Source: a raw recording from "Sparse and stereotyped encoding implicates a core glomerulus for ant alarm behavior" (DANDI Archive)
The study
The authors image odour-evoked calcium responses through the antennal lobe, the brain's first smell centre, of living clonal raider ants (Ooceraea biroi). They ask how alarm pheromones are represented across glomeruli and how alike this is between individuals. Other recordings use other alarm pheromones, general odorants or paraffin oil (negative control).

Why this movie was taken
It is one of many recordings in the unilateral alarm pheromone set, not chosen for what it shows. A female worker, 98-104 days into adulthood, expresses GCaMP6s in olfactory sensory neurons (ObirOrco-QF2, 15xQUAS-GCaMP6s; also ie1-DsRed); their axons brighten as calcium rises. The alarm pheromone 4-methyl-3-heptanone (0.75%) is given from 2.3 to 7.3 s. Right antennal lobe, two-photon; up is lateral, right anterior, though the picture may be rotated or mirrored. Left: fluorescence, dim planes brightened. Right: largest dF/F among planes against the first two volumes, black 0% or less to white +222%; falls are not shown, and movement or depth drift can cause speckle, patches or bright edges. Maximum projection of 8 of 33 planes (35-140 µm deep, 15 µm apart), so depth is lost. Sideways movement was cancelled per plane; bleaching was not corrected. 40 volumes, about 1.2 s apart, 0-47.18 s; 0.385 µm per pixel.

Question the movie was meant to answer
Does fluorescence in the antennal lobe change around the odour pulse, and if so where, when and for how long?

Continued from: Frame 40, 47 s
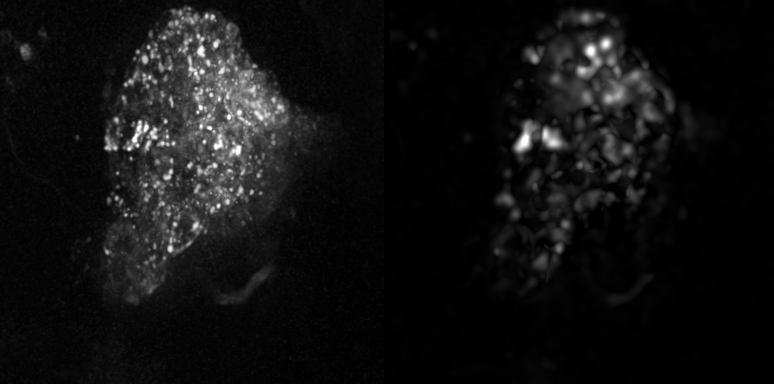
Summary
Olfactory sensory neurons carry odour signals from the antenna to glomeruli, where pheromone-driven calcium should brighten GCaMP6s in their terminals. At rest, that fluorescence outlined ring-shaped glomeruli and bright varicosities. Some outlines changed by 1–2 s, before the odour. During most of the pulse (2.3–7.3 s), mean dF/F over the lobe stayed near 3–6%, then jumped to about 12% at 7 s and 25% at 8 s and fell to 6% one volume later. The lobe was fairly still until 15 s, but similar bursts followed without odour at 16–18, 21–24 and 30–33 s, and from 35 s dF/F mostly stayed near 35–40%. Rings broke up or sharpened and structures outside the lobe appeared or vanished alongside these changes, so tissue shifting in depth probably caused most of them. At 18 s the glomeruli nearly repeated their 8 s arrangement and dF/F reached 22% with no odour. The lobe also drifted: later volumes rarely came near the pre-odour arrangement. Paired margin patches and far-tip spots became the brightest sites late on, but rose and fell with these shifts. One upper-margin patch did not follow them: it held about 23–33% at 10–15 s while the rest was quiet. A mobile strand beside the lobe changed shape throughout.

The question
Partly. Fluorescence does change around the pulse: weak patches appear from about 2 s, dF/F becomes broad at 8 s, just after odour offset, and has largely collapsed by 10 s. That broad rise is probably movement, since matching arrangements later give much the same dF/F without odour. It would also be unusual for this pheromone, which activated only a few of about 500 glomeruli at higher doses in this species (PMC11265976). The best candidate for a response is the compact upper-margin patch: faint at 6 s, about 30% by 10 s, held to 15 s, and down to 10% when the lobe shifted at 16 s. It persisted at 12 s, when the lobe lay closest to its pre-odour arrangement, and the same site also brightens from about 6 s in another recording of this ant with the same odour. Movement affects both recordings, so it remains a possible response to one glomerulus's input, not a confirmed one. The margin patch opposite the strand's side is weaker evidence, because it flares with every shift. A weak or brief response elsewhere is not excluded.

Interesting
1. The upper-margin patch is the one tracked site in the lobe whose dF/F does not follow the lobe-wide signal. Delayed, lasting input from one receptor type could explain it; low to moderate confidence, because a bright structure at a particular depth could do the same. Following this glomerulus through all 33 planes across repeated pheromone and paraffin-oil trials would test it.

2. The strand bends, splits and re-forms throughout, and its larger changes tend to fall in the same volumes as the lobe's larger shifts. It could be muscle, perhaps of the feeding apparatus; high confidence that it is mobile tissue, low that it is muscle or that it moves the lobe. Its dF/F may be movement alone. Anatomical staining and simultaneous filming of the mouthparts would test this.

3. The far-tip spots stay bright at 33, 40 and 47 s while nearby structure is rearranged, dimming at 34 and 46 s. Sustained or spontaneous input to a few glomeruli is possible; low confidence, because incomplete return of the tissue could do the same. Faster volumes with finer depth sampling, three-dimensional registration and a calcium-insensitive reference label in the same terminals would separate the two.

